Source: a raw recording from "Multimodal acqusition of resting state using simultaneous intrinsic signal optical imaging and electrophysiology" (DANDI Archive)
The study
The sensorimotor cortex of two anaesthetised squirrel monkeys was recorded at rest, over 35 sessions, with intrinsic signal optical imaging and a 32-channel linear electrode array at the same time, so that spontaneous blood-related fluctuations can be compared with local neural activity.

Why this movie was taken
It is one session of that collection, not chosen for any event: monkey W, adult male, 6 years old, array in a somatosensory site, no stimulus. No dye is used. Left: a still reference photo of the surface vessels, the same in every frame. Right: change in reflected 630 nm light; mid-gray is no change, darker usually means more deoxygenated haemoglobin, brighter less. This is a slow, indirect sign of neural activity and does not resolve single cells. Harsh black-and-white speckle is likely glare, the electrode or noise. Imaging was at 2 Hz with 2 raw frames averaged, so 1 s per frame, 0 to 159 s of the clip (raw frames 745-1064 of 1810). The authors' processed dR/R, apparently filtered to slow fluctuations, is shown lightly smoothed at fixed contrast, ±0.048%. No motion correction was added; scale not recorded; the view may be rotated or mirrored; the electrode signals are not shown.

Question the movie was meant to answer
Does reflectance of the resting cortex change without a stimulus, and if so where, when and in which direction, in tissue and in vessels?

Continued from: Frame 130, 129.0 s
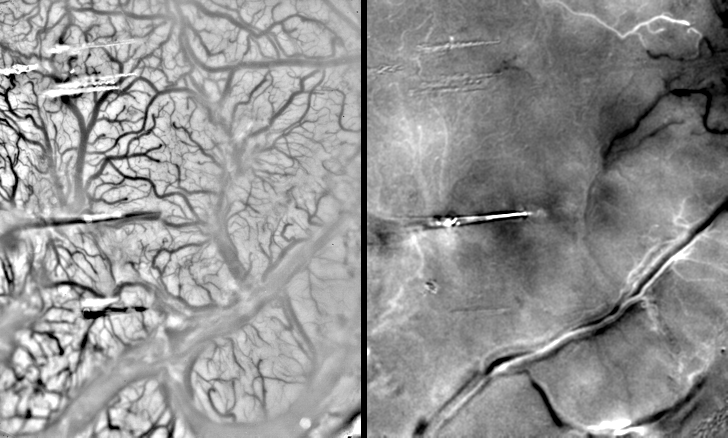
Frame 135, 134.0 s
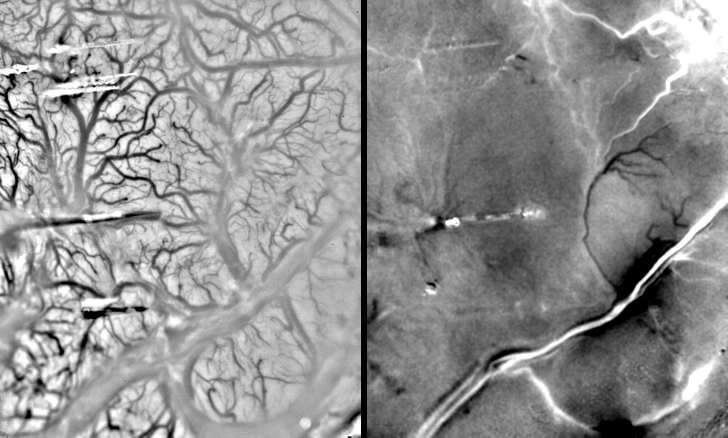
Two neighbouring vessels that seemed to share blood separate: the collecting vein probably drains increasingly deoxygenated blood from local venules, while the feeder route into its upper end is probably carrying better-oxygenated blood or changing calibre. The surface vessel and surrounding cortex become intensely bright. From 131 s brightness runs from there along the path of the dark thick branch, reaching near the vein by 133 to 134 s. It thins toward the vein and does not enter it, while a comb of fine venules and the vein darken together to the trunk. This favours an artery along that path, perhaps overlapping a venous branch; delayed drainage remains possible. I probably treated its dark phase at 129 s too readily as venous.

Tributaries and cortex flanking the trunk turn very dark as its upper stretch brightens, and the enclosed tissue darkens as its side rim vessels brighten. This only partly reverses the pattern of 123 s (spatial correlation about -0.5 around the trunk), and it may reflect a shared change in pressure or blood volume alongside oxygenation; the fine vessels show no matching displacement. The patch below the array changes little.

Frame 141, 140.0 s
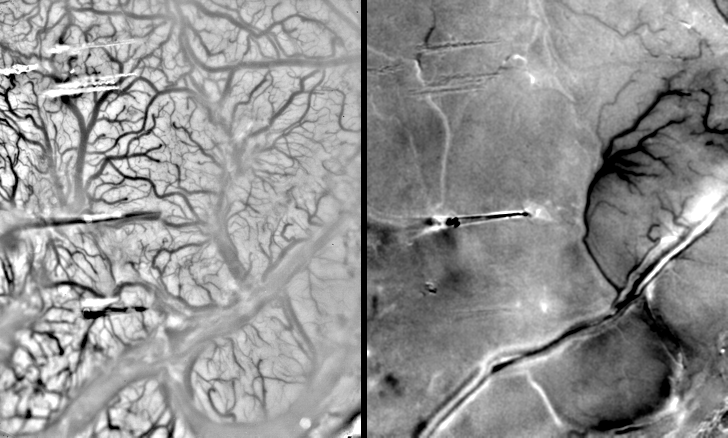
The venous tree is probably filling with blood rich in deoxyhaemoglobin, now including the feeder I read as an artery. Fine venules and the collecting vein darken steadily from 135 s. The feeder's brightness thins from 136 s and gives way first near the vein at 137 s, then outward by 138 s. By 140 s the feeder and venule comb form one very dark tree, with another distal vessel darkening too. This joining weakens the arterial reading of 134 s. The outward order suggests local venules contributed dark blood before the distant source did, though calibre change remains possible. The bright distal cortex fades by 139 to 140 s.

A dark stream appears in the trunk at the junction by 137 s and lengthens toward its far end, as expected if the tree empties there, helped by a darkening tributary opposite. Tissue beside the upper trunk flips from very dark to very bright, so blood volume may contribute as well as oxygenation. Cortex between array and vein brightens, while a patch below the array darkens.

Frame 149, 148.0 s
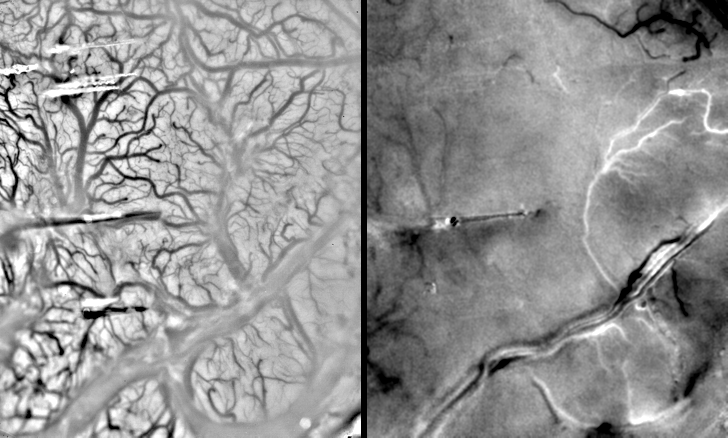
The venous tree swings from its darkest state to a sixth pulse of apparently better-oxygenated blood, probably as inflow overtakes oxygen use upstream. Darkness fades in the collecting vein and venule comb from 143 s, while distal branches stay dark through 145 s. By 147 s brightness is strongest distally and faint down the vein; by 148 s feeder, comb and vein form one bright tree to the trunk. Their shared swing further weakens the arterial reading of 134 s, although the near-simultaneous turn could include a calibre change.

The trunk's dark stream beyond the junction lightens by 147 to 148 s, as expected once the tree stops emptying dark blood. Tissue next to the comb and vein recovers from its own dark phase as the vein brightens, moving with it; only a small area farther from the vein darkens faintly, so the tissue does not oppose this pulse as it did the second and fifth.

A more distal vessel tree instead turns intensely dark along with cortex beyond it, so it probably does not supply this pulse. Across the trunk, the enclosed tissue recovers and its venules brighten, while a neighbouring tributary darkens. The tree above the array turns dark. Territories remain out of phase, with no driver identified.

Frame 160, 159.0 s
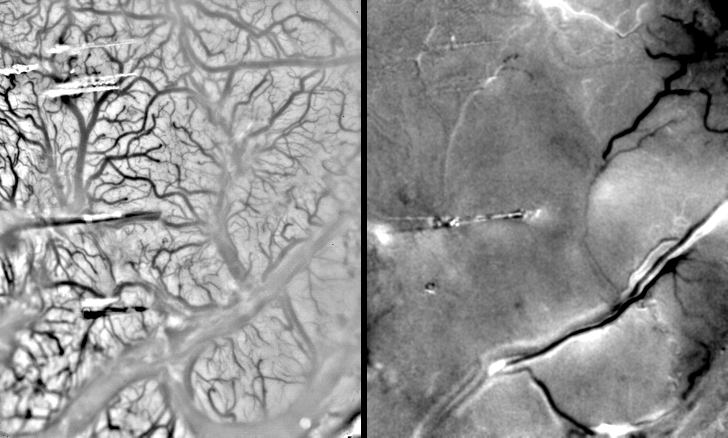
The sixth pulse of apparently better-oxygenated blood peaks around 150 to 152 s, and blood rich in deoxyhaemoglobin probably then replaces it. A thin dark line leaves the dark distal tree at 152 s, runs down the feeder to near the collecting vein by 154 to 155 s and thickens by 157 s, while comb venules and vein are still bright, then fading. The vein turns faintly dark to the trunk by 159 s. The distal tree did not supply the bright pulse, but it probably supplies this dark one. The order favours venous drainage diluted by local venules, but the feeder's abrupt end at the vein keeps an artery possible.

The patch between vein and trunk, near baseline at 150 s, brightens from 153 s and is clearly bright by 157 s, after the vein has peaked. Cortex across the vein darkens to about 155 s, then eases: separate territories. Across the trunk, enclosed tissue brightens as its rim vessel darkens.

Unstimulated cortex thus fluctuates in both directions, vessels sharply and tissue broadly, sometimes together and sometimes opposed. Because the field average is held near zero, a swing shared by the whole cortex cannot be seen, and neural activity, vasomotion and systemic drive remain unseparated without the electrode signals.

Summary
Resting somatosensory cortex consumes oxygen while arterial inflow replenishes it and veins drain it; 630 nm reflectance mainly follows the resulting deoxyhaemoglobin, with blood volume and vessel calibre contributing. No territory stayed fixed. The collecting vein carried six pulses of apparently better-oxygenated blood, strongest near 7, 31, 62-66, 107, 120 and 152 s, plus a weak one near 90 s. Dark phases came near 14, 44, 80-81 and 140 s. The gaps are irregular, but nearly all the variation lies between 0.01 and 0.1 Hz, as after a band-pass filter, which can itself shape onsets and alternating phases. The feeder usually led the vein, by about 2 s on average (correlation 0.75), which fits venous drainage, yet it sometimes swung alone and could stop abruptly at the vein, so its identity was never settled. Tissue beside the vein opposed it in the second and fifth pulses (24, 117-123 s), but moved with it at 63-66 and 74-80 s and followed it around 157 s. Across the trunk, the enclosed cortex followed its own course, dark at the rim at 37 s and bright at 123 s. Extremes around the trunk at 123 and 134 s partly reverse each other; fine vessels show no sign that the cortex moved as a whole.

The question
Yes: resting cortex changes reflectance without a stimulus, in both directions. Vessels change most sharply, and tissue changes in broader patches. The feeder and its distal branches are bright at 0 s in part, dark at 81 and 159 s; the collecting vein is bright at 37 and 123 s. Cortex between vein and trunk is focally dark at 123 s and bright at 159 s, and tissue around the array varies more weakly. One limit is important: the average over the field is near zero in every frame, here and in two other sessions checked, so the movie shows change relative to the rest of the field. A swing shared by the whole cortex is invisible, and some opposition between territories may come from the processing (negative correlations of this kind are described for global signal removal in PMC4923135). The physiological cause is answered only partly, because one wavelength cannot separate oxygenation from volume, and neural activity is not shown.

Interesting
1. Vein and adjacent tissue can oppose each other (24, 117-123 s) or agree (63-66, 74-80 s); over the whole clip they are only weakly related (correlation about 0.2). The vein may drain deeper or distant cortex, or local flow and oxygen use may be offset in time. I am confident of both patterns, not of their cause, and mean removal may exaggerate the opposition. Cross-correlation over all sessions in data without mean removal, with added isosbestic and laser-speckle imaging, would separate volume, flow and oxygenation.

2. The feeder usually leads the collecting vein, but the two have opposite sign in roughly a fifth of the seconds when both are clear, as at 134 s, and the feeder's dark signal can end abruptly at the vein (12, 159 s). It continues from the distal surface vessel beneath a large vessel that does not share its changes, and it does not narrow toward the vein. It could be a vein whose blood is diluted by local venules, or an artery showing vasomotion. I lean slightly to a vein, with low confidence. Fluorescein angiography and diameter measurement would decide.

3. Only a narrow stripe along one side of the broad collecting vein changes near the trunk, and parallel streaks in the trunk change as tributaries change (58 s in the lower vein; 140 s in the trunk). Unmixed laminar streams are plausible, with moderate confidence; displacement of the whole field is unlikely, but a small vessel running along the vein or local movement of the trunk is not excluded. Unprocessed frames and tracer injection would test this.

